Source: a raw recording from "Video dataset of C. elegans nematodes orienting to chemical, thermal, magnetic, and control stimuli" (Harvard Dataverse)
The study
The authors filmed groups of C. elegans in chemical, thermal or magnetic stimuli and in controls (no stimulus, cancelled field, sham coil current), to compare behavioural strategies using tracked animal centroids.

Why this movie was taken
It is one of many repeat assays, not chosen for what it shows, and may be uneventful. Nominally 20-30 wild-type (N2) day-1 adults were placed together in a droplet at the centre of a 10 cm agar square; they can crawl away only once it is absorbed, at an unrecorded time. Coils apply a 0.65 gauss field; its onset and direction in the image are unknown. Single greyscale USB-microscope view, no fluorescent marker: worms are small bright curves that merge when clumped and may leave or re-enter. Only the central ~36 mm is seen, roughly 56 µm/pixel (inferred). 360 frames, 5 s apart, about 30 min (inferred; no timestamps), so undulations are not resolved. Background subtraction dims worms that stay put for nearly the whole movie and leaves dark halos around clumps. Fixed lines, scratches or dots are taken as plate features, reflections or pen marks of unknown meaning.

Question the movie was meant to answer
How do the worms' positions change over time in this field, and do their movements show any directional preference?

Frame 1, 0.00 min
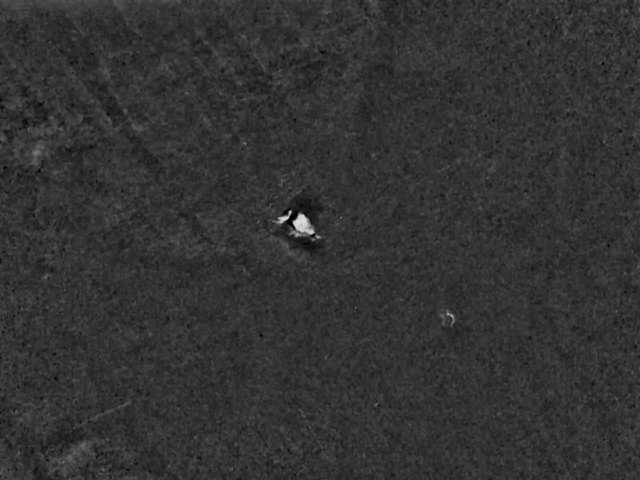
The subjects are adult hermaphrodite-stage nematodes, each about 1 mm long, probably on bare agar. *C. elegans* crawls by passing dorsoventral bends along its body: cholinergic motor neurons contract muscle on one side while GABAergic neurons relax the other. In other work, worms interrupt forward runs with reversals and sharp omega turns, so a population can drift toward a stimulus either by turning less often when headed the right way or by steering gradually. The AFD sensory neurons have been proposed to detect Earth-strength magnetic fields, though that claim is disputed. Here the test is whether worms spread evenly from the release point or favour one bearing in a 0.65 gauss field.

At this moment the group has not dispersed. Most visible worms lie packed in one clump about 2 mm across, too dense to count, with a smaller bundle beside it and thin ends projecting from its edges. Surface tension in the release droplet is probably still holding them together, although a single frame cannot show whether liquid remains or whether they are moving. One faint curved mark, roughly a worm length long and about 10 mm from the clump, could be an early leaver or a plate feature; only movement would tell. No directional preference can be read yet.

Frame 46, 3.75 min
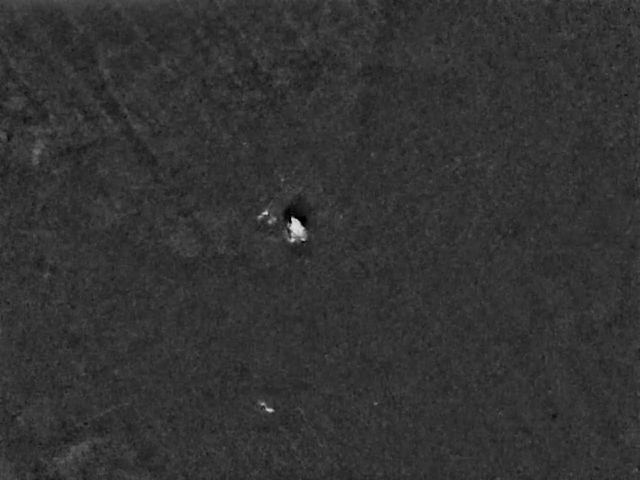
Most of the group is still held together, but at least one adult is crawling freely, so the faint curved mark in the earlier note was a worm. It lingers within about 1 mm for the first minute, heads in to roughly 6 mm from the clump, turns back out to nearly 9 mm, comes in again, and only then runs in a new direction, averaging about 0.14 mm/s along its path. It ends roughly 10 mm from the clump, as far as it started but on a different bearing. This doubling back between short runs fits local search by a worm off food; the reversals or omega turns behind each change of heading are not resolved.

The side bundle rejoins the clump, which keeps changing shape, so its worms are not paralysed. One or more worms appear beside it, are gone by the next view, then one or two appear on the opposite side. They probably left and rejoined, suggesting that any remaining liquid film holds them incompletely. With one clear traveller, no field-related bias can be inferred.

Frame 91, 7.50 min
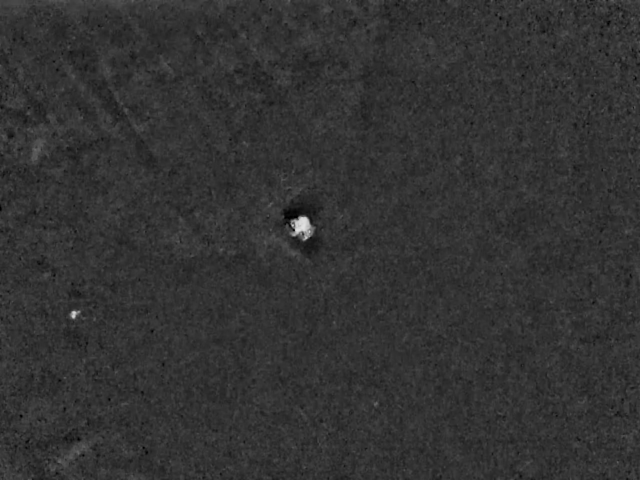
The lone adult continues to explore, while the rest of the group remains held together. It makes a long, nearly straight run at about 0.15 mm/s, curves, and reaches the edge of view by 5.67 min. It is absent at 6.25 min, then a worm, probably the same one, re-enters close to where it left, crawls about 5 mm inward, turns sharply near 7.0 min and curves round to end about 13 mm from the clump. It does not pause: it keeps stepping at roughly 0.13 mm/s, so its small net displacement over the last 40 s comes from the turn. A fast run followed by a change of course fits off-food search better than a fixed magnetic bearing, but one animal cannot settle this.

The worms beside the clump have drawn back into it, and it keeps changing shape without spreading. N2 carries a laboratory-derived, high-activity form of the NPR-1 receptor, which in other work keeps worms solitary [PMC6224195, PMC5730589], so residual liquid is a likelier restraint than social attraction.

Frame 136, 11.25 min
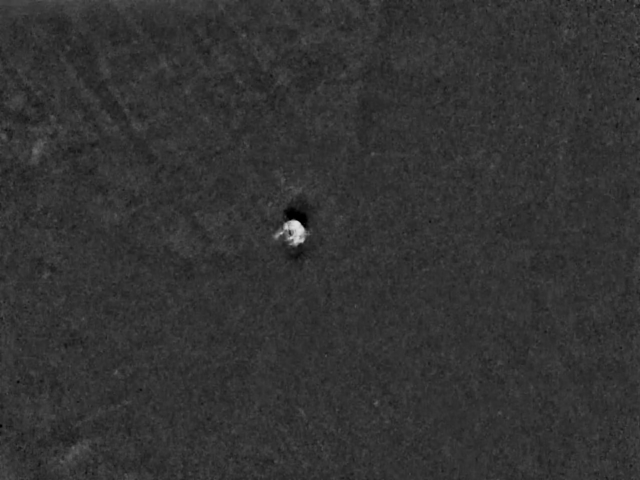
The lone adult keeps searching near the far side of the arena and then crawls out of view, while the rest of the group stays held at the release point. Its net shift over the first 40 s is less than 1 mm, but it has not stopped: it shuttles back and forth at about 0.14 mm/s over a 2-3 mm range until about 8.5 min, then runs outward at roughly 0.2 mm/s. It turns back briefly twice, reaches the edge at 9.33 min and is gone by 10.00 min. Repeated short runs with reversed headings are what off-food local search looks like at this sampling, whether made by reversals or tight turns. One exit gives no evidence of a preferred bearing.

Clumped worms push outward on one side at 9.33 min, and one lies just clear of the group near 9.75 min but is back with it 5 s later; the group then projects on the opposite side. The clump also shifts by about 0.5 mm, less than a body length, so its members are active but not escaping. At the end, bodies seem to curve around a small gap; worms following the margin of a shrinking liquid film could do this, although tangled crawling would look similar.

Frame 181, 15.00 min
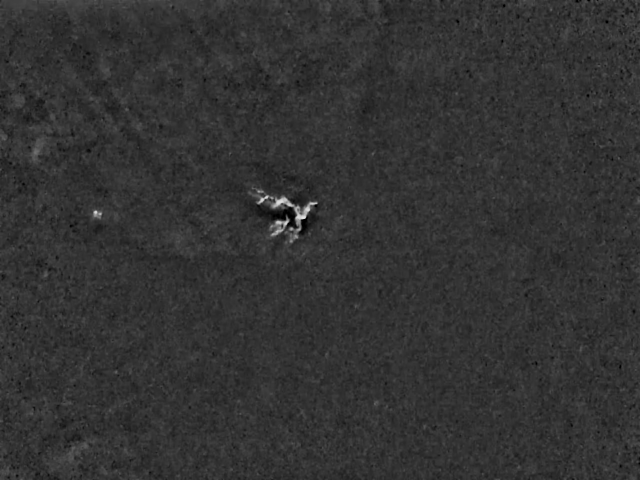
The restraint at the release point is failing, and the group is starting to disperse. The clump, still compact at 12.50 min, pushes out several arms by 12.75 min, stretches by 13.75 min, becomes an oblique band by 14.33 min, and opens into branching strands nearly 4 mm across by 15.00 min. The strands exceed a worm length, so they must contain several adults. Probably the free liquid has soaked away, giving bodies traction on the agar while thin water films still stick neighbours together. This supports capillary trapping over social attraction, though the liquid itself is not visible.

The first clean departure comes at 11.33 min, when the projecting worm detaches and crawls away along the line of the projection. It crosses the arena at roughly 0.19 mm/s and leaves view by 12.67 min. Another adult detaches near 13.85 min and continues outward on the same side at about 0.13 mm/s. Two similar departures could hint at a bias, but worms leaving a shared edge are not independent, and the strands spread along several axes.

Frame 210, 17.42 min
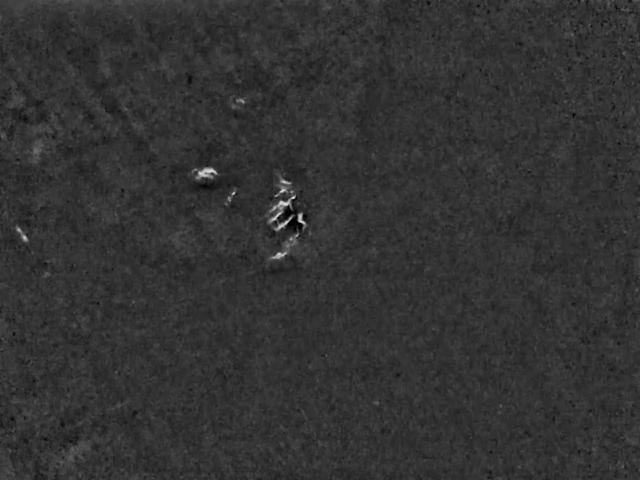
Dispersal is now under way: adults leave the release point singly or in small groups instead of being pulled back. The earlier traveller reaches the edge of view by 15.84 min, while several others break free. One appears to cover about 5 mm in 25 s, near 0.2 mm/s, a sustained forward run; another bends sharply off its outward course. The remaining group opens into a row of separated strands nearly 5 mm long, probably because the drying film no longer binds it as a whole, though neighbours still adhere.

Most departures share one half of the arena. One adult instead leaves on the opposite side, gets about 3 mm out by 16.00 min, then curves round past the group at about 0.2 mm/s and joins the others by 16.67 min, so its course was not set simply by where it broke free. This strengthens the hint of a bias, yet magnetic steering is only one explanation: odour, temperature, worm trails or an ordinary curved run could do the same, and the field direction is unknown. At the end, adults that had been crawling separately meet about 5 mm out and at least two stay in contact, so this is an encounter after release, with no sign that they left together.

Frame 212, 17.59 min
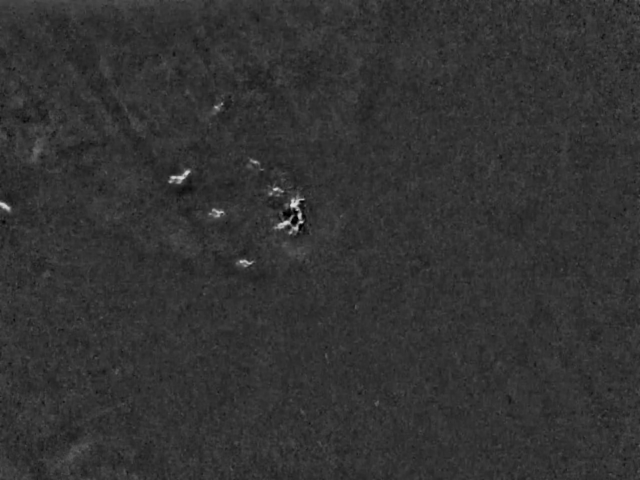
The worms are now shedding into a directed outflow while those left behind draw together again. One adult peels off one end of the group and covers about 2 mm in 10 s, near 0.2 mm/s, and others leave the opposite end, shrinking the remnant from nearly 5 mm to about 2 mm long. Its roughly parallel strands rejoin into a branched ring around a gap, so the film has probably thinned without vanishing: worms with enough traction escape, while neighbours that touch still stick.

The adults that met about 5 mm out move on side by side for about 1.4 mm. Because they came together after leaving the group, the film of the droplet did not bind them from the start; contact, a film newly shared between their bodies, or the same cue could keep them aligned.

All clear travellers advance broadly toward the same side at roughly 0.1-0.2 mm/s, one reaching the edge of view, and another reorients before joining that trend. The bias strengthens, but shared exits and touching animals mean fewer independent choices than worms, and the cue remains unknown.

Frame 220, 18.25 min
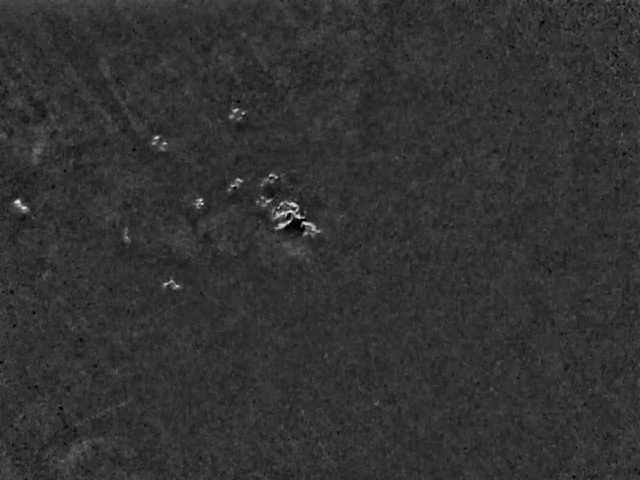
Dispersal continues, but the outflow loses its common heading as several adults reorient. The side-by-side worms first shift about 1 mm back toward the release point, then part: one runs outward at roughly 0.2 mm/s, the other turns inward, leaving them about 4 mm apart 15-20 s later. Their easy separation and different bearings fit brief contact or a thin shared film better than a common guiding cue.

A worm reappears where one left the view and crawls inward, probably the same animal after a turn. Another runs outward at about 0.16 mm/s, then slows and shifts its body axis, while a third advances in bursts. This run-and-turn pattern resembles off-food local search.

Among the remaining worms, the ring opens into arching strands, with one projection now facing away from the outflow. Adhesion is probably still weakening. Free worms remain concentrated in one half of the arena, but these changing headings weaken the case for a fixed bearing; where worms happened to escape may explain much of the bias.

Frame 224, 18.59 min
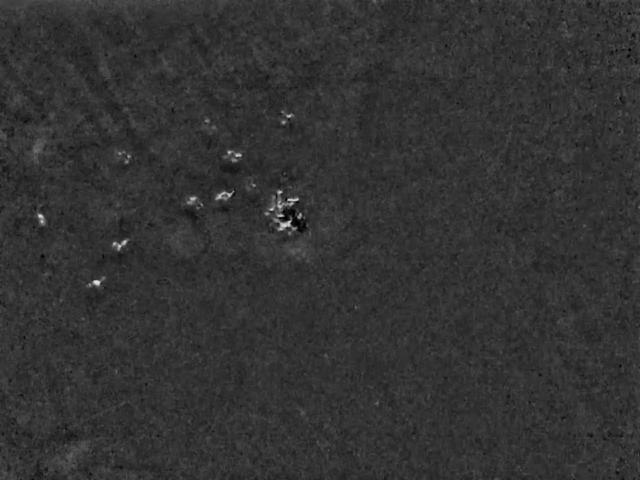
The free adults are now in individual search, each with its own mix of runs, curves and pauses. One sustains a nearly straight outward run of about 4 mm in 20 s (0.2 mm/s), while another crawls first toward the release point, then arcs outward. Two worms cross broadly: the one farthest out on its flank moves about 2.8 mm sideways, against the common heading, while another, faint at times, probably takes a steeper outward course. A further worm stays within about 0.6 mm, perhaps in brief reversals, and the returner at the edge moves inward and then stalls.

The remaining group radiates arms, including one facing away from the outflow, but that arm is withdrawn by 18.50 min and the worms gather into a tangle about 2.4 mm across. Adhesion or entanglement therefore probably still resists escape on that side. All clearly free worms remain in one half of the arena, yet their headings disagree. That argues against steering along one shared bearing, but 20 s of mixed headings cannot separate one-sided release from weakly biased turning, and at least one worm had earlier curved into this half from the other side.

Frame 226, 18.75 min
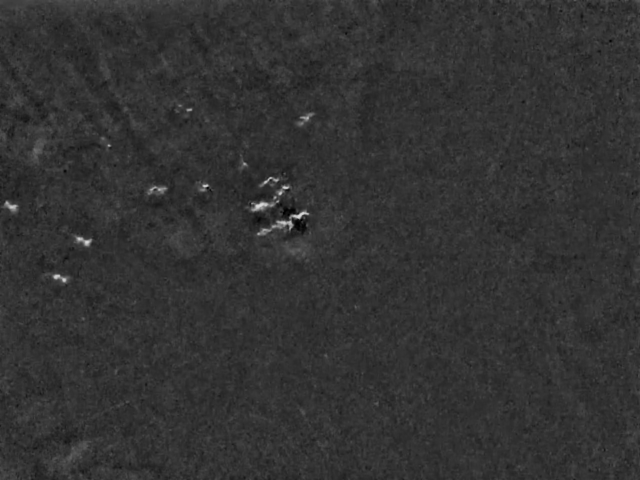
Most of the free adults now run in the same broad direction, so the disagreement in headings noted earlier was short-lived. The returner near the edge ends its stall and heads outward again, and the two worms flanking it run almost parallel; all three cover about 2 mm in 10 s, near 0.2 mm/s, as does one closer in. Three more advance more slowly the same way. There are two exceptions: a worm roughly 5 mm out on the flank moves about 1 mm against the flow, and a faint one nearer the group drifts inward.

The agreement is weaker evidence than it looks. The worms lie in one half of the arena, so simply continuing away from the release point points them the same way, and most headings fall within about 25 degrees of that outward line. The returner's renewed outward course, made far from the droplet, would also fit biased turning toward a cue, but 10 s of agreement could be chance, and magnetic, thermal or chemical cues look alike here.

The remaining tangle reopens into roughly parallel, wavy strands about 3 mm across, some pointing along the outflow. The bends suggest active crawling as adhesion loosens again.

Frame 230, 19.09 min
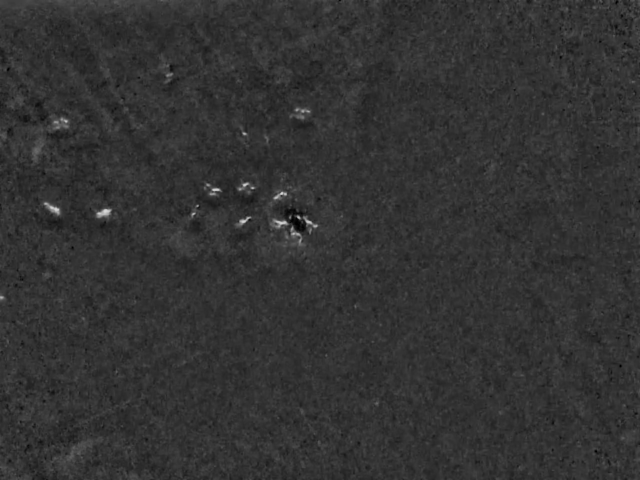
The main group is now breaking into individual crawlers. At least three adults that were strands of it crawl separately within about 3 mm, and the remnant shrinks to a loose cluster of radiating arms, some pointing away from the outflow. Adhesion is probably failing on several sides, yet clear escapes remain on one. Background subtraction darkens the long-occupied centre, so worms there may be hidden, and part of the "gap" I described earlier may be this halo.

Far worms mostly keep the shared heading: one leaves view, another reaches the edge at about 0.18 mm/s, and two more average 0.14-0.16 mm/s. However, one stalls, swings its body axis and then runs on a different bearing, while another moves outward, backs up about 0.8 mm and drifts sideways, probably a reversal and turn. The flank worm makes almost no net progress. The bias therefore persists at population level alongside frequent individual reorientation, compatible with biased turning or one-sided release.

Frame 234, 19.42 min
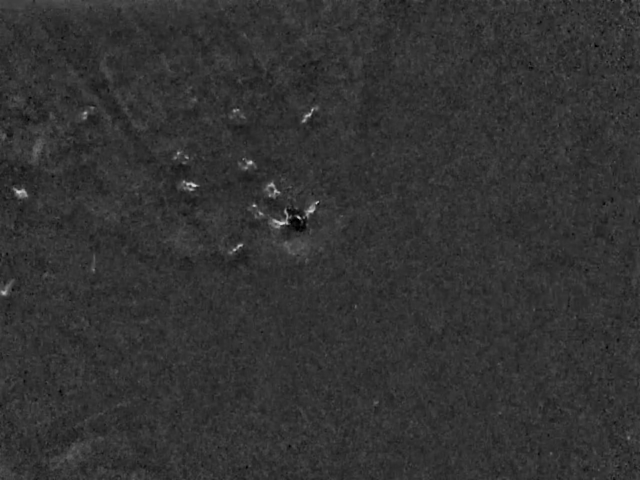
The far adults are reorienting again, and their shared heading breaks up. One stalls, turns roughly a right angle and runs sideways to the outflow at about 0.2 mm/s. Its neighbour first shifts about 0.5 mm back toward the release point, then resumes outward at a similar speed, which fits a short reversal followed by a forward run. Two others farther along the flank drift inward at roughly 0.1 mm/s, and a worm reappears near where one left view. The sideways runner looks thin and faint on its new axis, so worms that seem to vanish may only be poorly lit.

Closer in, one adult runs outward at about 0.17 mm/s, and another near the remnant forms a small loop, perhaps an omega bend or two touching worms. The remnant keeps rearranging, and an arm now faces away from the outflow without a clear escape.

Free worms still occupy mainly one half. These varied turns argue against a fixed magnetic bearing, but local search after a one-sided release and weakly biased turning both remain possible.

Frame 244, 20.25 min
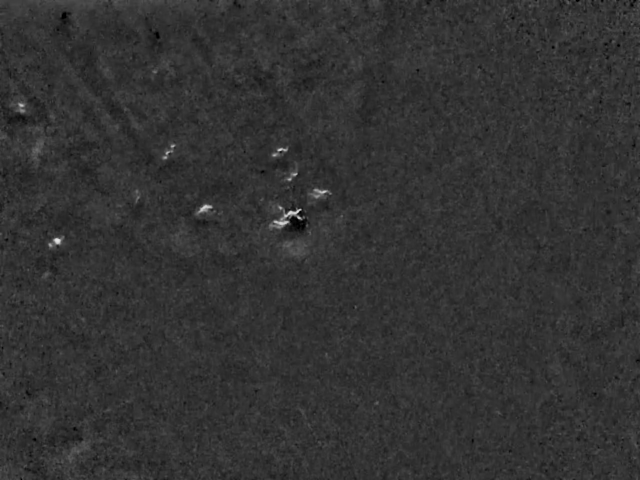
Free adults alternate between committed runs and local search while the release group loses more members. One crawls outward almost straight for about 9.5 mm in 50 s (0.19 mm/s). A near neighbour starts on a similar heading, covers roughly 3.5 mm in 25 s, then stalls and wanders within about 1 mm, probably reversing or turning. Another advances about 4.5 mm with a pause, and the flank worm, which had made almost no net progress, now runs nearly 3 mm outward in 15 s on its own bearing until it is too faint to follow. At least one worm leaves through the edge of view, and several thin, faint ones cannot be followed.

One worm appears to crawl inward and merge with the group, so worms may still rejoin by chance collision. The remnant shrinks to about 2 mm of crossing bodies, but hidden worms make a count unsafe. One adult is now clearly detached on the side facing away from the main outflow, though only about 2 mm out.

That escape suggests adhesion is weakening there too. Occupancy remains one-sided, but interrupted runs still do not separate biased turning from one-sided release.

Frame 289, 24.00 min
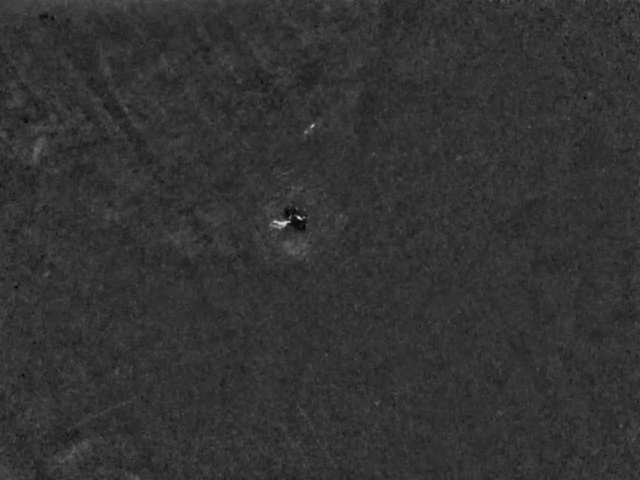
The release group finishes dispersing, this time with escapes on the far side as well. By about 20.7 min two adults that broke free there run outward on nearly parallel courses at roughly 0.17 mm/s, across the direction of the main outflow, and fade from sight near the edge of view by about 21.4 min. Two others that also emerge there curve round the group instead, pass beneath it at 20.83 min and enter the common half within about 20 s. One of these first swings through a sector free of earlier travellers, then arcs across the common half at about 0.16 mm/s and reaches its edge by 23.34 min. Worms that start on the far side and still end with the others make one-sided release an incomplete explanation of the bias; a cue could turn them, but so could ordinary curved runs, and the two that left on another course show no rule.

One clear mover remains near the centre, 5-7.5 mm out. It fidgets with little net gain until about 22.4 min, crawls steadily but slowly (0.05 mm/s) past the group for a minute, then turns and heads back toward the release point: slow wandering, not committed migration.

The bright strand at the release point keeps its shape from about 20.4 min, so I may have wrongly counted it among active worms; it could be inert animals or a subtraction residue.

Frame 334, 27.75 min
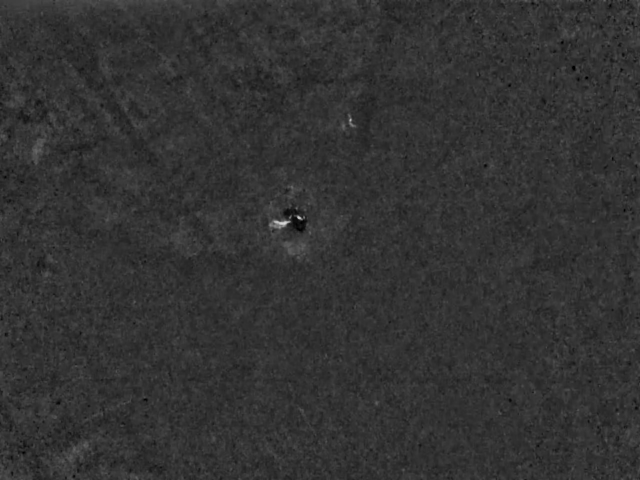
The last clear adult near the release point crawls slowly but persistently, with no fast run. It continues inward to about 3.5 mm from the group by 25.17 min at about 0.04 mm/s, lies almost still for 50 s, then turns around and moves outward to about 6.8 mm by 27.4 min at the same pace. Its body alternates between extended and compact or bent, so it is flexing actively. During each leg its successive 5 s steps point the same way and its path is hardly longer than its net displacement, so reversals and tight turns do not explain why it gains so much less than the roughly 0.2 mm/s of earlier runs. Slow locomotion from drag, fatigue, injury or low motor drive is more likely.

It is not quite alone. At least one earlier leaver, probably two, comes back into view along the edge of the common half between about 24.2 and 26.1 min, wanders there and leaves again; worms were easy to miss in that corner because their contrast inverts. Leaving view was therefore not always lasting departure, and these worms were not holding an outward bearing.

The bright strand at the release point holds its shape for nearly four more minutes, strengthening the case for inert bodies, residue or a subtraction artefact over active worms. No further departure is evident.

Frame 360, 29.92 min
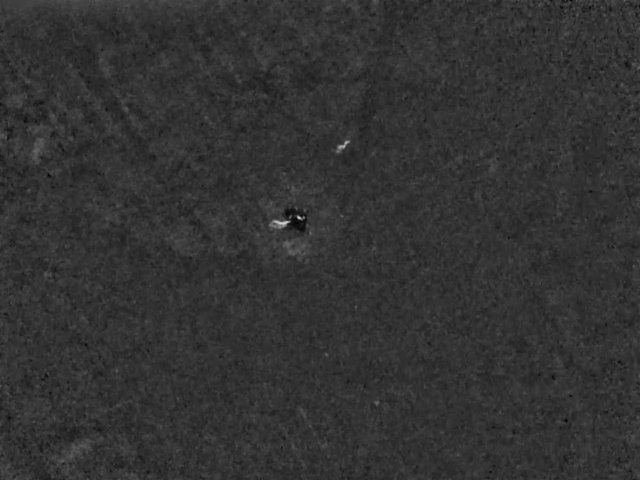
The last visible free adult stays about 5-7 mm from the release point and turns inward again, slowly. It shifts by less than a body length between views near 6.6 mm until about 28.50 min, with its body compact or bent. Over the next 65 s it nets about 1.5 mm inward, roughly 0.025 mm/s, then extends to about 1 mm along that inward heading and almost stops in the last 20 s. The small steps in one direction, made with an increasingly straight body, again fit slow or intermittent crawling. Reduced motor drive, injury or drag could each explain it.

The strand at the release point remains fixed, and no new worm departs.

Across the movie, free worms moved mostly into one half, including several that broke free on the other side, but frequent reorientation, contact between worms and an unknown field direction leave magnetic preference unproven. This slow animal may not represent those that left.

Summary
In *C. elegans*, alternating contraction of dorsal and ventral muscle drives crawling, while reversals and turns, known from other work to be set by sensory circuits, redirect it. Here release appeared to gate dispersal. From 0 to about 12.5 min most adults stayed in one compact but shape-changing clump, so they were active but restrained, probably by residual liquid. One early worm searched alone, doubling back repeatedly, and left view by 10.00 min; the next clean departure came at 11.33 min. The clump stretched at 13.75 min and opened into branching strands by 15.00 min. Between about 15 and 21 min adults escaped singly or in small groups, running at roughly 0.1-0.2 mm/s, mostly into one half, with stalls and turns that resemble off-food local search. Several broke free on the opposite side, and at least three of those curved round the group into the common half. By 24.00 min most had left view, though at least one came back along the edge until about 26.1 min. One slow adult remained, 3.5-7.5 mm from the release point. A strand at the release point, already recognisable at 19.42 min, kept its shape to the end, so some of what I read as active group there was probably inert bodies or subtraction residue.

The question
The movie answers this partly. It shows position over time clearly: confinement (0.00 min), loosening (15.00 min), then one-sided outflow (18.59 and 19.42 min), when nearly all clearly free worms lay in one half. Of 15 tracked crossings of a circle about 6 mm from the release point, 11 fell in one quadrant and none in the opposite one, although some animals may count twice. The first free worm (0.00 min) began in the other half but left through the common one; the last (29.92 min) lay outside the main outflow sector. Headings agreed best at 18.75 min but diverged at 18.25 and 19.42 min, and the agreement was no tighter than expected from worms moving away from the centre. So the group showed a directional bias, but not a steady shared bearing. The movie cannot show magnetic preference: field direction and onset are unknown, worms touched and were not independent, and many left view. In one sham-current movie worms crossed the same circle on all sides; in one cancelled-field movie crossings were again uneven, so a lopsided outflow does not by itself need a field. One movie per control settles nothing, and independent tests found no magnetic orientation in N2 [PMC5898909, PMC9985618].

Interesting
First, release was abrupt after a long hold, suggesting that capillary adhesion, not choice, sets departure time. The sham and cancelled-field groups were also held as clumps for about 10 min or more, so the hold does not need this field. I am moderately confident. Varying droplet volume, imaging the film and comparing *npr-1* mutants with N2 would test it.

Second, adults that broke free on the far side at about 16 and 20.7 min curved round the group and joined the others, while two more left on a different course. This makes the place of escape an incomplete explanation of the bias; turning toward a cue or ordinary curved runs could each account for it. In other work, single worms without any stimulus can hold directed courses for tens of minutes [PMC3818405]. My confidence in a cue is low. Releasing worms singly, rotating or cancelling the field, and comparing turn rate with heading at higher frame rate would separate these; AFD-defective worms could then test a sensory basis.

Third, the last adult moved far more slowly than its earlier companions, at about 0.04-0.05 mm/s on its steady legs and 0.025 mm/s late on. Its steps pointed consistently one way within each leg, so the slowness is real within the inferred scale and frequent reversals do not explain it; injury, drag or low motor drive remain. High-speed imaging and a gentle touch would help, and touching the fixed strand would show whether it is alive.

